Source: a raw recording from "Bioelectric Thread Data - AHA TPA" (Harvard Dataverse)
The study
The authors make fibrin threads seeded with human iPSC-derived cardiomyocytes (WTC-GCaMP6f line), meant to carry excitation between pieces of heart tissue. In the study's protocol, Matrigel-coated threads receive 95% cardiomyocytes and 5% human cardiac fibroblasts. Cell density, cell purity and maturation protocol are varied.

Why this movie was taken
It is one of several microscope videos of threads in culture at different ages and conditions. This thread carries purified cardiomyocytes at high seeding density ("6M"), 7 days after seeding. No stimulation is recorded. It is a single brightfield view converted to grey: dark means less transmitted light, and calcium is not reported. It was filmed through a microscope with a consumer camera at 29.97 frames/s; every second frame is kept, giving 300 frames 66.7 ms apart, 0-19.95 s, the whole recording. Frames are shrunk from 1920x1080, with one fixed contrast and gamma 0.7. There is no scale, and magnification differs between movies. Whole-field shifts may be stage or camera shake. Thick, dark regions may hide internal detail.

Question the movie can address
What does the thread look like at this age and density, and does any part of it move, where and with what timing?

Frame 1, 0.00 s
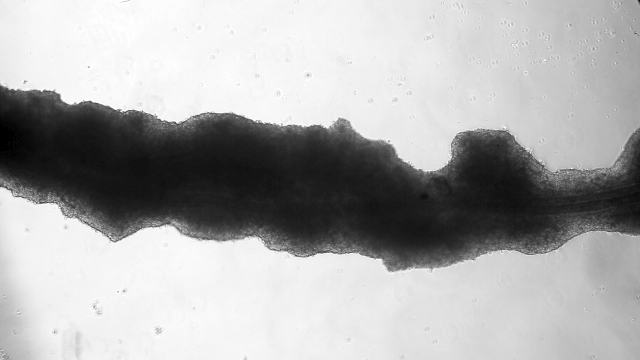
Human iPSC-derived cardiomyocytes have built a thick sleeve of tissue around a fibrin thread, which is meant to carry excitation between pieces of heart muscle. Immature cardiomyocytes of this kind usually beat without pacing: spontaneous depolarization lets calcium in, the sarcoplasmic reticulum releases more, and sarcomeres shorten, while gap junctions pass the action potential to neighbours. In the study's protocol, a few cardiac fibroblasts supply matrix and help compact the tissue; how many this purified thread holds is not stated. Brightfield cannot show voltage or calcium, so the recording tests only the mechanical output: whether the sleeve contracts, and whether separate regions move together.

Seven days after dense seeding, the cells have joined into one continuous but uneven mass. It blocks most light along much of its length and bulges into lobes, probably where seeded cells clumped and compacted. Where the sleeve thins beside the large lobe, parallel lines run along the axis, most likely the fibrin core. The granular, translucent margin is only a thin layer of tissue, so its outline should reveal shortening best. Few loose cells or fragments lie outside, but changes of medium would have washed them away, so this does not tell how many seeded cells were retained. One frame cannot tell whether the muscle is resting or contracting.

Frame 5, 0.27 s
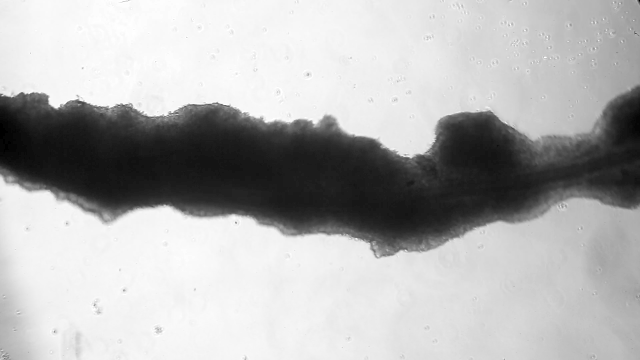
The cardiomyocytes have begun a strong contraction. No stimulation is recorded, but a single contraction cannot tell a spontaneous beat from a paced one. The tissue stayed still through 0.13 s, so the first frame showed it at rest. By 0.20 s lobes and margins along the whole visible length were moving, and by 0.27 s displacement had grown sharply. Particles lying beside the thread barely move, which rules out stage shake.

The thick sleeve slides along its own axis, toward its thick end, almost as one piece: by 0.27 s it has gone about a tenth of its width, while landmarks along it keep their spacing to within about 1%. The shortening that pulls it must therefore lie mostly in tissue beyond the view. The thinner end swings sideways most and bends the fibrin core with it, probably because uneven muscle around a flexible core pulls asymmetrically. The thick part also looks about 13% narrower. Muscle keeps its volume and should thicken as it shortens along the axis, so the tissue is more probably rolling or tilting, although cells shortening around the core could contribute; blurred margins suggest it also leaves the focal plane.

Onset within about one frame interval fits electrically coupled cells. Conduction cannot be inferred, because the thread drags passive regions along and because other day-7 cardiomyocyte fibrin threads conducted at about 3.7 cm/s (PMC6004416), so a wave could cover about 2.5 mm between frames.

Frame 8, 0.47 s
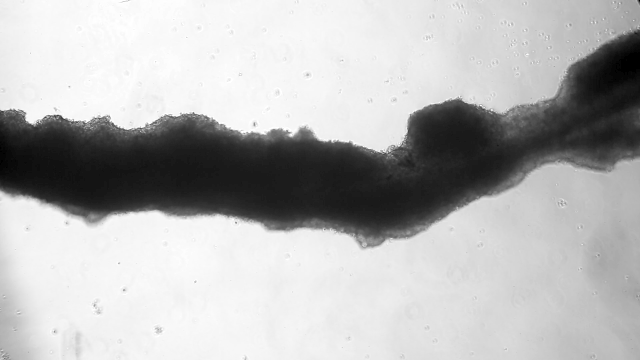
The cardiomyocytes are still developing force, but the contraction is nearing its peak, about 0.3 s after movement began. The tissue moves fastest up to 0.33 s, more slowly by 0.40 s and only slightly by 0.47 s, with no clear recoil yet. Such slowing is expected as cross-bridge force comes into balance with the stretched core and the rest of the tissue.

Two movements dominate. The sleeve slides toward its thick end by about a quarter of its own width, and the thin region beyond the large lobe swings toward the lobed side. Landmarks along the thick part keep their spacing to within about 1.5%, far too little to account for the slide, so muscle outside the view probably pulls this segment along. The bend is more local: across the cleft beside the lobe, the margins close by about a fifth. Muscle massed off the core's axis would probably pull the thread into such a curve, although force from outside the view could contribute here too.

The thick part also probably rolls. Its translucent rim on the side opposite the lobe has shrunk to about half its resting width, while the rim on the lobed side stays as wide as before and regains sharpness. This asymmetry weakens true thinning as the explanation for an outline now about a quarter narrower.

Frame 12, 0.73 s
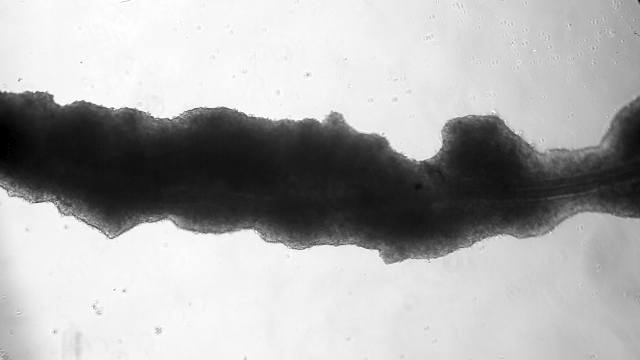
The cardiomyocytes are now relaxing. After a brief plateau near 0.47-0.53 s, the tissue recoils clearly by 0.60 s. The thick sleeve slides back most between 0.53 and 0.67 s, then slows, while the large lobe and the thin region keep swinging quickly through 0.73 s. This lag is probably mechanical, a flexible segment straightening, and does not show that its cells relax later.

Underneath, SERCA is probably returning calcium to the sarcoplasmic reticulum and the sodium-calcium exchanger exporting some, so cross-bridges detach. Sarcomeres cannot actively lengthen, so the bent fibrin core and stretched matrix probably supply the restoring force. The core's parallel lines straighten and sharpen as the bend opens, and the lobe moves away from the thick end.

The thick part also broadens, and its translucent rim reappears on the side opposite the lobe. This supports reversible rolling and a return toward focus, although some true thickness change remains possible. Relaxation is still incomplete.

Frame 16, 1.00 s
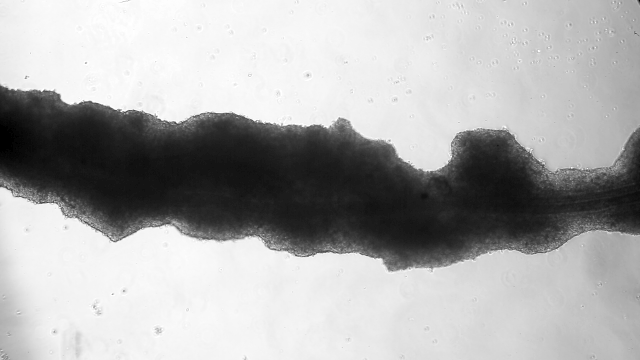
The cardiomyocytes are finishing relaxation, and the thread is settling without a new contraction. The large lobe and thin region still swing back quickly until 0.80 s, then each step is roughly half the one before, leaving only a slow creep by 0.93-1.00 s. The thick sleeve moves much less, and its far end shifts slightly the opposite way, so the thread also pivots a little as it unbends.

A smooth approach with no overshoot fits a soft, damped structure. Most cross-bridges have probably detached, and the elastic core is pulling against viscous tissue and medium, although slow calcium removal could also prolong the tail. Motion alone cannot separate these.

The lobe keeps its shape, so it is mostly being carried along. Its granular margin sharpens while the core's lines fade, which indicates a focus change or residual roll; the earlier sharpening of those lines therefore cannot be credited to straightening alone.

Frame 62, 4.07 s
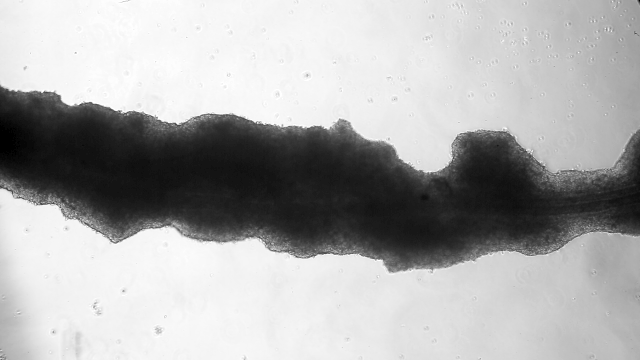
The cardiomyocytes have completed three more full contractions and returned each time to nearly the same relaxed shape, so the first contraction was not a one-off. Movement begins near 1.17, 2.17 and 3.17 s, so the thread beats once per second from the first onset at about 0.17 s, with intervals that agree to within a few milliseconds. In the last of these beats the tissue is moving by 3.20 s, near peak bend at 3.47 s, relaxing by 3.60 s and almost settled by 3.94-4.07 s, matching the earlier beat's timing. Immature cells whose inward currents repeatedly bring them to threshold could set such a rate; other fibrin threads at day 7 beat at 0.84 ± 0.15 Hz (PMC6004416). The evenness is unusual for that, however. Unpaced clusters of iPSC-derived cardiomyocytes vary from beat to beat by about 3% (PMC6773847), so pacing that was not recorded has to be considered.

The bend again concentrates in the cleft between the thick sleeve and large lobe, which nearly closes. The thin neck beyond it tilts while keeping about the same length, so it is probably mostly carried along. This repeatable path favours fixed muscle distribution and thread stiffness as its cause, but cannot locate the pacemaker.

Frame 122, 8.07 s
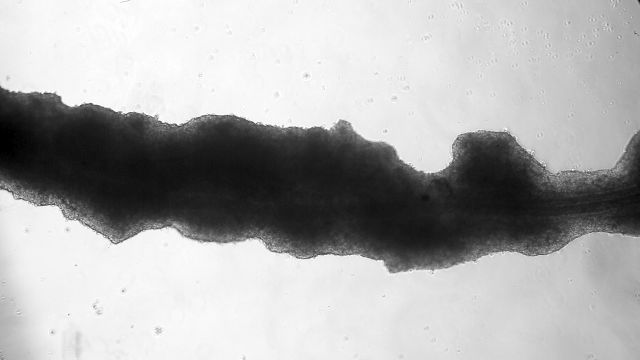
The cardiomyocytes are still beating and have relaxed again, with no clear lasting change in tissue shape since 4.07 s. They contract four times, with movement beginning near 4.18, 5.18, 6.18 and 7.18 s. The lobes, neck and cleft return to almost the same resting form after each bend, so the muscle shows no obvious contracture or failure to relax.

The rhythm is now measured directly as one beat every 1.001 s, with no beat missed or early and successive intervals differing by only a few milliseconds. Regular pacemaker depolarization, probably through calcium cycling together with membrane currents such as the funny current, could set the rate. It would normally leave more scatter than this, so an external stimulus at 1 Hz fits at least as well.

In the last beat the bend develops mostly by 7.34 s, the thin end swings slightly further until 7.47 s, and recoil is well under way by 7.67 s. The neck again tilts without clear shortening, while the next lobe is carried along with it.

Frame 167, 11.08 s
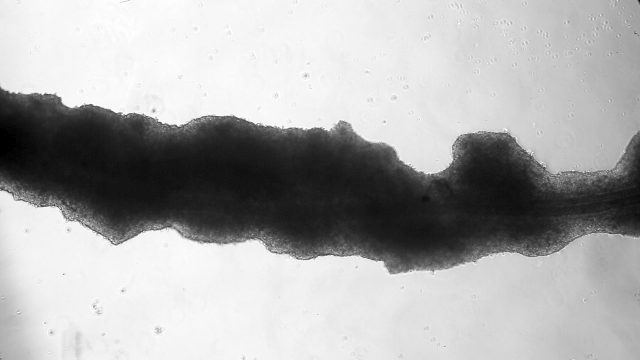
The cardiomyocytes keep contracting and fully relaxing with little visible change in the tissue. Three more beats begin near 8.18, 9.18 and 10.18 s. From the first beat on, the intervals average 1.001 s and scatter by only about 1-2 ms. That is at least ten times tighter than unpaced clusters of iPSC-derived cardiomyocytes, whose intervals scattered by about 26 ms (PMC6773847). Coupled pacemaking cells average out one another's noise, but one beat per second is also a common pacing setting, so this precision shifts the balance toward unrecorded pacing without proving it.

Force again builds quickly. The bend is large by 10.34 s, the large lobe and thin end swing further until 10.48 s, recoil is just starting at 10.54 s, and the thread is nearly straight by 10.81 s. It is quiet again at 10.94-11.08 s with the same lobes and cleft. Such complete recovery suggests that calcium released in each beat is cleared before the next and that ATP supply keeps up, so neither resting tension nor fatigue is visibly accumulating.

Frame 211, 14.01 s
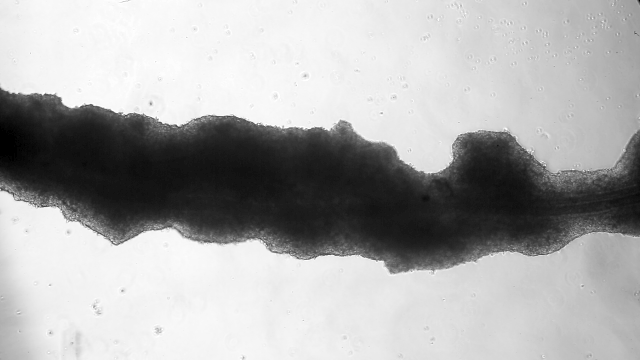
The cardiomyocytes are still contracting on schedule and relaxing fully, so the thread's mechanical output has not visibly changed over about 14 s. Three further beats begin near 11.18, 12.18 and 13.18 s, again 1.001 s apart, and each carries the sleeve, lobe and neck through nearly the same stroke as the first. The lobes and cleft return to nearly the same resting form.

In the last beat bending peaks near 13.48 s, most recoil is over by 13.74 s, and the tissue is almost at rest by 13.88 s. Movement therefore fills roughly three quarters of each cycle. That leaves a short diastole, probably enough at this rate for SERCA and the sodium-calcium exchanger to lower calcium and cross-bridges to detach. A much faster rhythm might leave relaxation incomplete.

The core's parallel lines merge into a dark band at peak, then reappear during recoil, supporting repeatable roll or out-of-plane tilt. Any slight shortening of the neck cannot be separated from that tilt.

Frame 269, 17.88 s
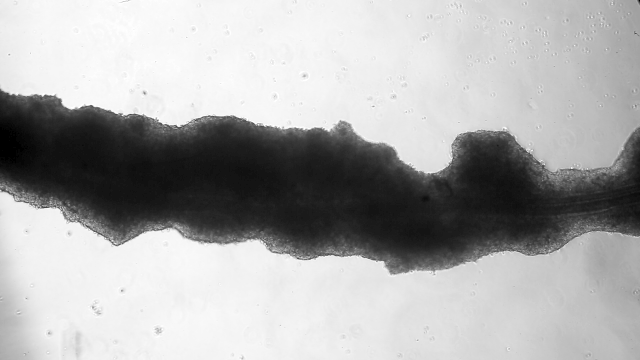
The cardiomyocytes have kept their rhythm and their mechanical output, and the tissue again returns to the same resting shape. Four more beats begin near 14.18, 15.19, 16.19 and 17.19 s, each about 1.001 s after the one before. The neck repeats even the tail of its recoil: at 16.88 s it was still creeping down from the previous contraction, and it occupies almost the same position at 17.88 s.

The last beat bends the thread most near 17.48 s, and is largely reversed by 17.75 s. Such repeatability suggests that each action potential releases a similar amount of calcium, which SERCA and sodium-calcium exchange then clear, though brightfield cannot show this. The tissue is quiet only from about 17.01 to 17.15 s, so diastole is short.

The neck and next lobe swing as one piece without separate twitching. This fits coordinated muscle, but passive towing would look alike. The sleeve's resting position has meanwhile crept a few percent of its width away from the lobed side while debris on the dish stays put, so the resting shape is kept but not the exact place.

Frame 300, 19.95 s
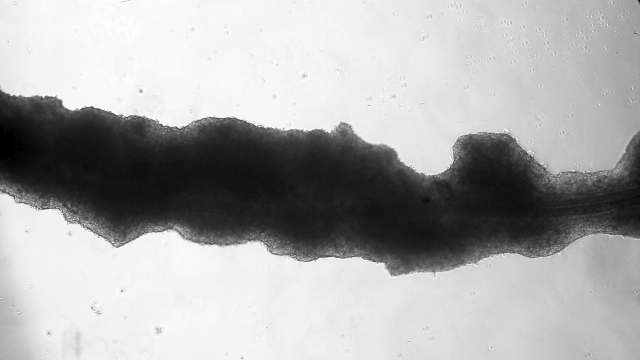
The cardiomyocytes end the recording as they began, contracting strongly once per second and recoiling to nearly the same resting form. Beats begin near 18.19 and 19.19 s, the last of 20. Each landmark's stroke stays within a few percent of its first value, so there is no sign of fatigue. Over all nineteen intervals the period is 1.001 s with a scatter of about 1-2 ms, about 0.2% or less. Unpaced iPSC-derived clusters scatter by about 3% (PMC6773847), so unrecorded 1 Hz pacing is now the likelier source of the rhythm, although unusually well entrained pacemaking cells are not excluded.

The cleft beside the large lobe again folds almost shut, bending peaks near 19.48 s, and most recoil falls between 19.55 and 19.82 s. The neck is still creeping at 18.95 s, and sits nearly the same one second later, so the tail of relaxation leaves only a brief rest before the next beat. Slow calcium removal or viscous drag could explain this. The only lasting change is a slow shift of the resting thread away from the lobed side, by about 5% of the sleeve's width at its thick end and less at the lobe and neck.

Dense muscle at day 7 therefore bends its fibrin core in one coordinated motion, but brightfield cannot show whether excitation travels along the whole thread.

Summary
Seven days after dense seeding, human cardiomyocytes form a continuous, lobed sleeve around a fibrin core and work as one contractile tissue. It contracts 20 times in 19.95 s, once every 1.001 s, none missed, and each landmark's stroke stays within a few percent of its first value. In each beat, the muscle starts pulling within about 0.2 s of the cycle's start (0.13-0.20 s in the first), bends the thread most near 0.5 s and recoils mainly from 0.55 to 0.8 s. A slow creep follows, leaving only a short rest.

Calcium-triggered cross-bridge cycling probably supplies the force; calcium removal and the stretched core and matrix probably return the thread. The thick sleeve slides along its axis by about a quarter of its width while its own landmarks keep their spacing to within about 1.5%, so much of the shortening probably lies outside the view. Bending concentrates at the cleft beside the large lobe, while the neck swings largely as a carried segment. Rolling or tilt also contributes: the sleeve looks about a quarter narrower at peak, whereas muscle shortening along the axis should thicken. No fatigue or contracture is visible. Beat intervals scatter by only about 1-2 ms, against about 26 ms in unpaced iPSC-derived clusters (PMC6773847), and a day-1 unpurified thread in the same dataset twitches about every 4 s with intervals differing by up to 0.2 s. Unrecorded 1 Hz pacing is therefore the likelier source of the rhythm, though not proven.

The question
The movie clearly answers what the thread looks like and whether it moves. The frame at 0.00 s shows the resting tissue: a thick, opaque sleeve, a large lobe and a thinner neck where the core's lines are visible. The whole visible segment moves, most strongly at the thin end beyond the lobe. The frames from 0.20 to 0.73 s show contraction and recoil, and the kymograph shows the regular one-second timing.

Where force originates is only partly answered: the visible sleeve shortens little as it slides, and towing, rolling and defocus mix with shortening. Conduction and pacemaker location are not answered, and pacing is suggested only by the regularity. One thread cannot show what density, purity or age contributes.

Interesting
1. The thread bends repeatedly at the cleft. Asymmetric muscle or a locally compliant core could create this hinge. I am confident of the location, not the cause. Mapping sarcomere alignment and core stiffness, then trimming the lobe, would test this; repeated folding might also strain cell junctions there.

2. The whole thread's resting position shifts gradually away from the lobed side between 0.00 and 19.95 s, by about 5% of the sleeve's width at the thick end and less at the large lobe and neck, while debris on the dish stays put. The tissue may be pivoting or its matrix creeping under cyclic load; medium flow is also possible. The small shift is fairly certain, its cause is not. Longer recording with contraction blocked would separate these.

3. The last tenth of the recoil takes about 0.2 s, more than half of the time left before the next beat. Slow calcium clearance or viscous drag could limit faster rates; I cannot choose between them. Simultaneous GCaMP6f and motion imaging at several pacing rates would show whether calcium falls before the thread settles, and switching any stimulator off would show whether the one-second rhythm is the tissue's own.

